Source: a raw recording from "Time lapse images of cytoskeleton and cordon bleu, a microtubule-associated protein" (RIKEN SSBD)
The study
The authors ask how microtubules affect condensate formation and actin assembly by the actin nucleator Cobl (cordon-bleu) at epithelial junctions, using live cells and purified proteins. This recording is cell-free.

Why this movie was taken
It is a control without Cobl or microtubules, in a set that also has actin with full-length Cobl or its WH2-containing D5 fragment, each with or without taxol-stabilized microtubules. The record lists two actin-alone movies; which conditions this one was paired with is not stated. Actin (1 µM rabbit skeletal muscle, 20% Alexa Fluor 488-labelled, shown in grey) was mixed as monomers into polymerization buffer at room temperature with 0.5% methylcellulose. The glass carries inactivated (NEM) myosin to tether filaments. Concentrations are from the general protocol. TIRF shows only labelled actin close to the glass. Single panel, 91 frames, 10 s apart, 0 to 15 min; 0.16 µm per pixel, field 82 µm. The delay between mixing and the first frame is unknown. The file appears already background-subtracted (inferred) and was lightly smoothed, with one fixed contrast (gamma 0.85) and no bleach or drift correction; brightness cannot be compared with other movies.

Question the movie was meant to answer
What does actin do over time in this assay when neither Cobl nor microtubules are added?

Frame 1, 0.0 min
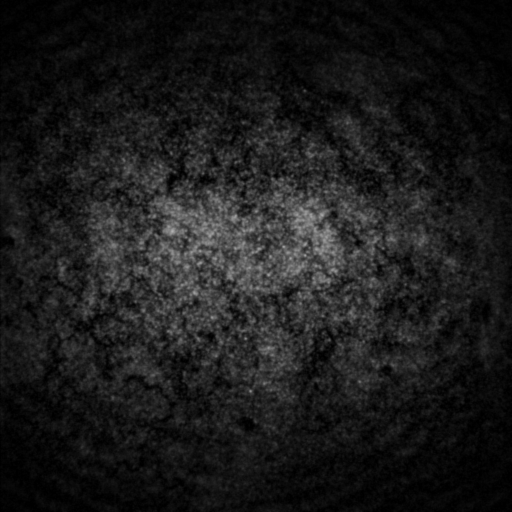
The system is purified muscle actin, with no cell and no nucleating protein. Actin monomers carrying ATP must first form a nucleus of about three subunits. Dimers and trimers fall apart quickly, so this step is slow and rare, and it is the step that nucleators such as Cobl are thought to bypass. Once a nucleus survives, elongation is easy: from other work, a barbed end in 1 µM actin adds roughly ten subunits per second, or 1 to 2 µm per minute, because the monomer pool is well above the critical concentration of about 0.1 µM. Methylcellulose crowds filaments toward the glass, and inactivated myosin holds them there without pulling them along. The movie therefore tests how many filaments actin starts by itself, and how fast they grow, as the baseline for Cobl and microtubules.

At this moment actin shows no clearly resolved filaments. The labelled protein gives only a mottled haze with fine speckles, which probably reflects monomers in solution and actin stuck unevenly to the coated surface. Short oligomers would be too small to tell apart from these speckles. The brighter centre most likely follows the illumination, so it should not be read as more actin there. Actin thus appears to be before, or very early in, visible assembly.

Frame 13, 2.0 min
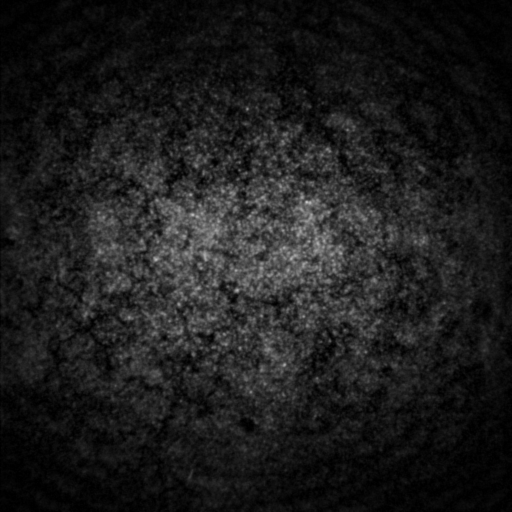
Actin is still mostly in its slow nucleation phase: after two more minutes it has built no network and no long, lasting filaments, and the speckled haze is much as before. The first hints of polymer are a few short rods. Two compact ones showed in the central region at about 1.7 min and faded within 10 to 20 s. One vanished, but the brighter one leaves a fainter spot at the same place, and a faint sliver of roughly 1 to 2 µm lies near the lower edge now.

The brief rods are probably short filaments, or small actin clumps, moving in and out of the thin lit layer. The one that left a spot may still be held at one point with the rest tilted away, while the other probably drifted off. Disassembly is a less likely reason for their dimming, because 1 µM actin is well above the critical concentration, if most of it is still monomer. At the elongation rate given earlier, a 1 to 2 µm filament needs only about a minute to grow, so the scarcity of filaments fits rare nucleation better than slow elongation, although poor capture at the glass could also hide some.

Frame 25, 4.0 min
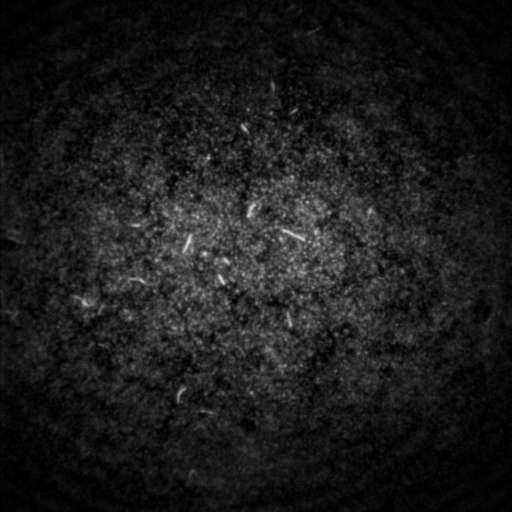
Actin has now passed its visible lag: stable filaments are accumulating at the glass, from almost none to roughly 35 lasting ones by 4.0 min, many of them dim because the edges are weakly lit, with about 100 µm of filament in total. They lie scattered at varied angles, without branches or a common origin, as expected if each began from its own spontaneous nucleus.

Elongation is harder to see than arrival. A filament just right of centre stays a thick rod of about 2 to 2.5 µm until 3.8 min, then is a thin line of nearly 4 µm 10 s later, with about the same total signal. That is far faster than barbed ends grow at 1 µM, so probably two overlapping filaments slid apart, or a tilted one lay down. Another below it shows a short hook at its end at 3.3 min that is gone 10 s later, so that was a passing contact and not growth.

Some filaments shift and turn, so their tethering is loose. One left of centre appeared within 10 s already about 3 µm long, too fast for growth alone, so it probably formed in solution and then landed. The rising count therefore mixes nucleation with capture.

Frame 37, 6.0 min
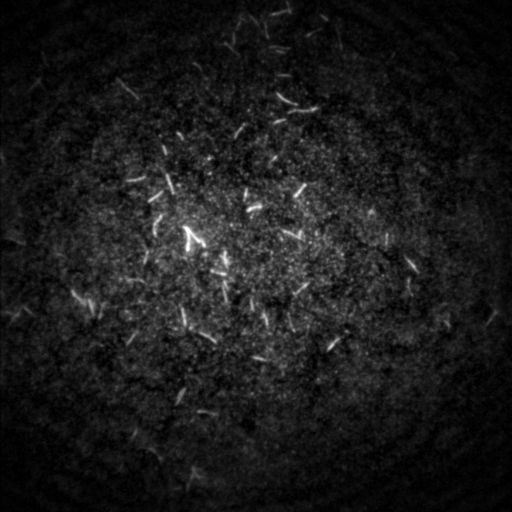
Actin is now gaining polymer at the glass mainly by gaining filaments: total filament length more than triples, from about 100 to about 350 µm at a fairly steady pace, while separate filaments or touching groups roughly double to about 75. Spontaneous nucleation probably continues, but many newcomers are already 2 to 4 µm long when first seen, so much of the rise is probably filaments that formed in solution and were then pressed down by methylcellulose and caught by myosin.

Elongation of the captured filaments is at most modest. One just left of and below centre goes from about 2 to 3.5 µm, but a second short rod joins its upper end from 4.8 min, so the gain need not be growth. The one right of centre stays near 4 µm, and another rod lands across its end from 5.2 min. Tethers may hinder the growing ends: in other work, denser inactivated myosin strongly changed how often filament growth paused (PMC4375888). The ends may also lie outside the lit layer.

Left of centre, a bright arc landed over an existing filament between 5.3 and 5.7 min and became a V. With no branching protein present, this is probably overlapping or crowding-bundled filaments, not a branch.

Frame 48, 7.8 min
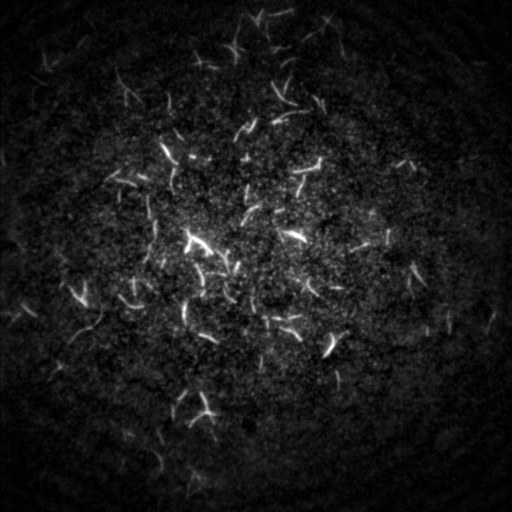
Actin keeps adding filaments to the glass: total length rises from about 350 to about 600 µm and separate filaments or groups from about 75 to 100, while typical lengths stay near 2 to 5 µm. Capture explains much of the gain: below the V left of centre, a filament nearly 5 µm long appears between 7.3 and 7.5 min, far too quickly for elongation. Nucleation probably continues in solution, unseen. Filaments already held show little steady lengthening, so growth at the captured ends still looks hindered or partly hidden.

The filaments are now close enough to meet. Right of centre, a thin V gives way within 10 s to one thick, bright rod, probably because methylcellulose pushed filaments side by side, as it does to actin above about 0.2 to 0.3% in other work (PMC2443286), although another filament landing on top is possible. Near the lower edge, a single rod becomes a three-armed figure as further rods arrive beside and across it from 7.0 min. Without a branching protein, this is most likely overlap, so such shapes alone would not demonstrate branching in a Cobl movie.

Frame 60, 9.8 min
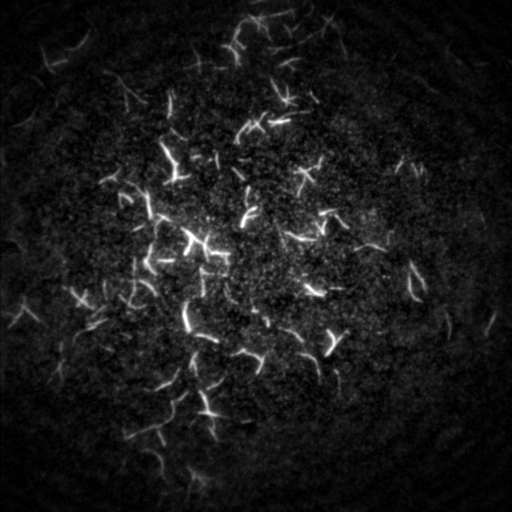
Actin is still gaining polymer, but more by joining than by standing alone: total filament length goes from about 600 to 740 µm while separate filaments or groups slip from about 100 to about 90, because many newcomers now land on or beside filaments already held. The V left of centre gains one rod at its lower end by 9.0 min and another across it by 9.5 min, starting a local tangle.

These contacts look changeable. The thick rod right of centre opens into crossing pieces by 8.5 min and is a thinner, longer filament by 9.8 min, so any side-by-side bundling there was a temporary association. The three-armed figure near the lower edge also rearranges its arms, which supports overlap over branching. Without a crosslinker, crowding alone probably holds filaments weakly.

Below the centre, a thin filament already held is joined at 8.5 min by a second rod of about 3 µm and then by a third, making one bent line of about 8 µm by 9.0 min. End-to-end annealing is known for actin, but the line turns by nearly a right angle at one joint, too sharp for a single stiff filament, so overlap is more likely there.

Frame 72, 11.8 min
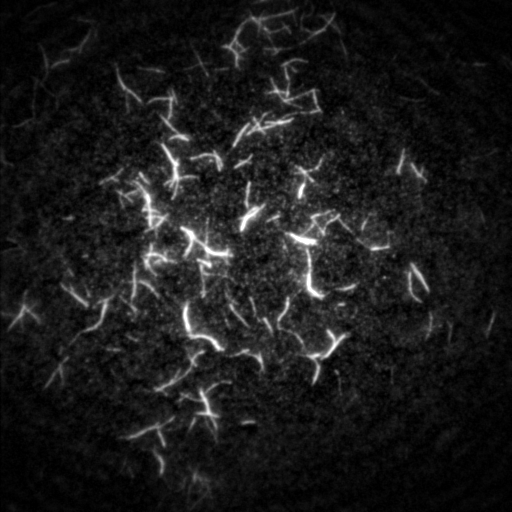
Actin is now mainly thickening and linking the clusters it already has rather than filling empty glass: separate filaments or groups fall from about 90 to 80 as they merge, while total length still rises from about 740 to nearly 900 µm. Right of centre, a thin filament becomes a thick, bright rod by 10.8 min, as expected if methylcellulose crowding aligns another filament beside it. By 11.5 min a span of 4 to 5 µm joins that rod to the one below, within 10 s. A short rod had come and gone in that gap since about 10.2 min, so a filament was captured or swung into the lit layer rather than growing across.

Below and left of centre, two neighbouring rods meet by about 11.2 min and stay as one bent line of roughly 11 µm through 11.8 min. Annealing is possible, but the sharp bend where they meet favours overlap.

Elongation of held filaments remains weak: the paired filaments at the far right keep nearly the same lengths. Hindered ends may explain this. Falling monomer is another possibility; the haze between filaments has dimmed by about a third, which would fit, but bleaching would do the same.

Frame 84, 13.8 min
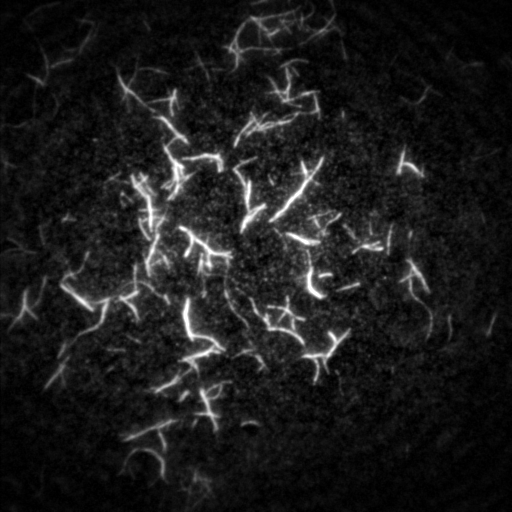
Actin keeps reorganizing and joining filaments it already has: separate filaments or groups fall further to about 70 and total length creeps up only to about 930 µm, but the polymer signal on them rises by about a fifth, so new filaments mostly thicken existing lines. Right of centre and above the middle, a thick rod of 2 to 3 µm shifts and extends in stages after 12.2 min, becoming a nearly straight rod of about 13 µm by 13.3 min. That is several times faster than barbed ends should elongate at 1 µM, so filaments were probably captured and aligned by crowding, perhaps with some annealing.

The far-right pair also gains a partner: by 13.0 min one member continues into a neighbour below. Elsewhere contacts fail: a thin link right of centre has given way to separate crossing pieces by about 13.2 min, while below centre newly arrived rods form a crossed figure that meets a curved filament by 13.5 min. This again fits weak, crosslinker-free association, and much of the glass remains bare.

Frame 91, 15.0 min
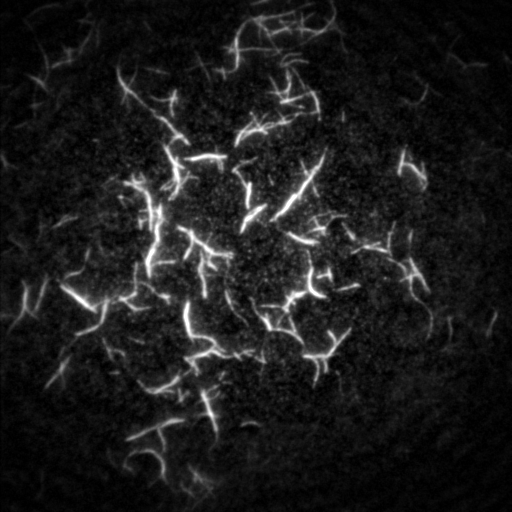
Actin ends the recording still rearranging rather than filling the glass: some contacts form as others break, and separate filaments or groups stay near 65 to 70. Left of centre, a rod of about 6 µm brightens by 14.2 min and reaches 10 to 12 µm by 14.8 min, overlapping the rod above. That is too fast for elongation alone, so another filament probably landed or slid alongside. Below and right of centre, the crossed figure joins the neighbouring curved rod within the last 10 s.

Other contacts are brief or shift. A thin filament bridges two clusters at 14.7 min and is free at one end again by 14.8 min. A hooked rod above them becomes a T, its end reaching past the short arm by 14.7 min, as two overlapping filaments could do by sliding. The long straight rod right of centre persists, so some crowding-driven alignments do last.

As a baseline, actin alone assembles after a lag of a few minutes into scattered, loosely associated clusters. Total length now rises by only about 20 µm per minute, against about 140 between 4 and 8 min, but polymer is still being added to the clusters. The slowing may mean fewer new filaments, less capture or more overlap; it does not show that polymerization has finished.

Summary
Purified actin assembles here without a cell or a nucleator: monomers must form a rare, unstable nucleus before the filament can elongate. At 0 min actin shows only a speckled haze, and by 2 min just a few short or transient rods. Filaments then accumulate at the glass, about 35 by 4.0 min, 75 by 6.0 min and 100 separate filaments or groups by 7.8 min, while their total length rises from about 100 to 350 to 600 µm. Elongation is hard to see: apparent lengthenings mostly came in sudden steps or when another rod joined, and isolated held filaments grew little. Many newcomers were already several micrometres long, so they probably formed in solution before methylcellulose and inactivated myosin brought them to the glass. From about 8 min the filaments increasingly met, aligned and crossed. Separate groups then fell to about 65 to 70 as clusters thickened, joined and came apart, including a straight rod of about 13 µm from 13.3 min. Total length levelled off near 950 µm, but polymer signal on the filaments rose by about 70% between 9.8 and 15.0 min. At 15.0 min much of the glass was still bare.

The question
Without Cobl or microtubules, actin still polymerizes, after a visible lag of a few minutes from the first frame, into scattered filaments that gather into loose, changing clusters. The 0, 4.0 and 7.8 min frames show the lag and rise; 11.8 and 15.0 min show the slowing gain in length and the reorganization. The movie answers clearly what accumulates at the glass, but only partly how actin assembles. Nucleation, capture and elongation are mixed, the mixing delay is unknown, and total polymer in solution was not measured. The slowing does not prove completion, since signal was still being added. This control alone cannot show what Cobl or microtubules change, and replicates vary: the second actin-alone recording reached less than half this total length by 15 min.

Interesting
First, late newcomers often join existing filaments while nearby glass stays bare: about two thirds of new pieces after 9 min appeared within about a micrometre of older ones, against about 40% for random placing. Moving or growing filaments add to this. Crowding-driven attraction could favour it, since methylcellulose above about 0.2 to 0.3% bundles actin in other work (PMC2443286), or myosin could be patchy; I am moderately confident of the pattern, not the cause. Varying methylcellulose and mapping labelled myosin would help separate them.

Second, captured filaments seem to elongate little even while new ones arrive: most isolated ones changed by less than 0.25 µm per minute, against an expected 1 to 2. Inactivated myosin may hinder their ends; in other work its density strongly affected pausing, although growth between pauses was near normal (PMC4375888). Ends may also leave the lit layer, or monomer may fall. The dimming haze would fit falling monomer but also bleaching. Confidence is moderate, because overlap limits tracking. Changing myosin density, adding fresh monomer and measuring pyrene-actin in bulk would test this.

Third, neighbouring rods become long continuous lines faster than elongation allows. Annealing is possible, but sharp bends at some junctions and the later separation of other contacts favour overlap or weak bundling; confidence in annealing is low. Mixing two differently labelled, preformed filament populations would distinguish end-to-end joints from side-by-side overlap.

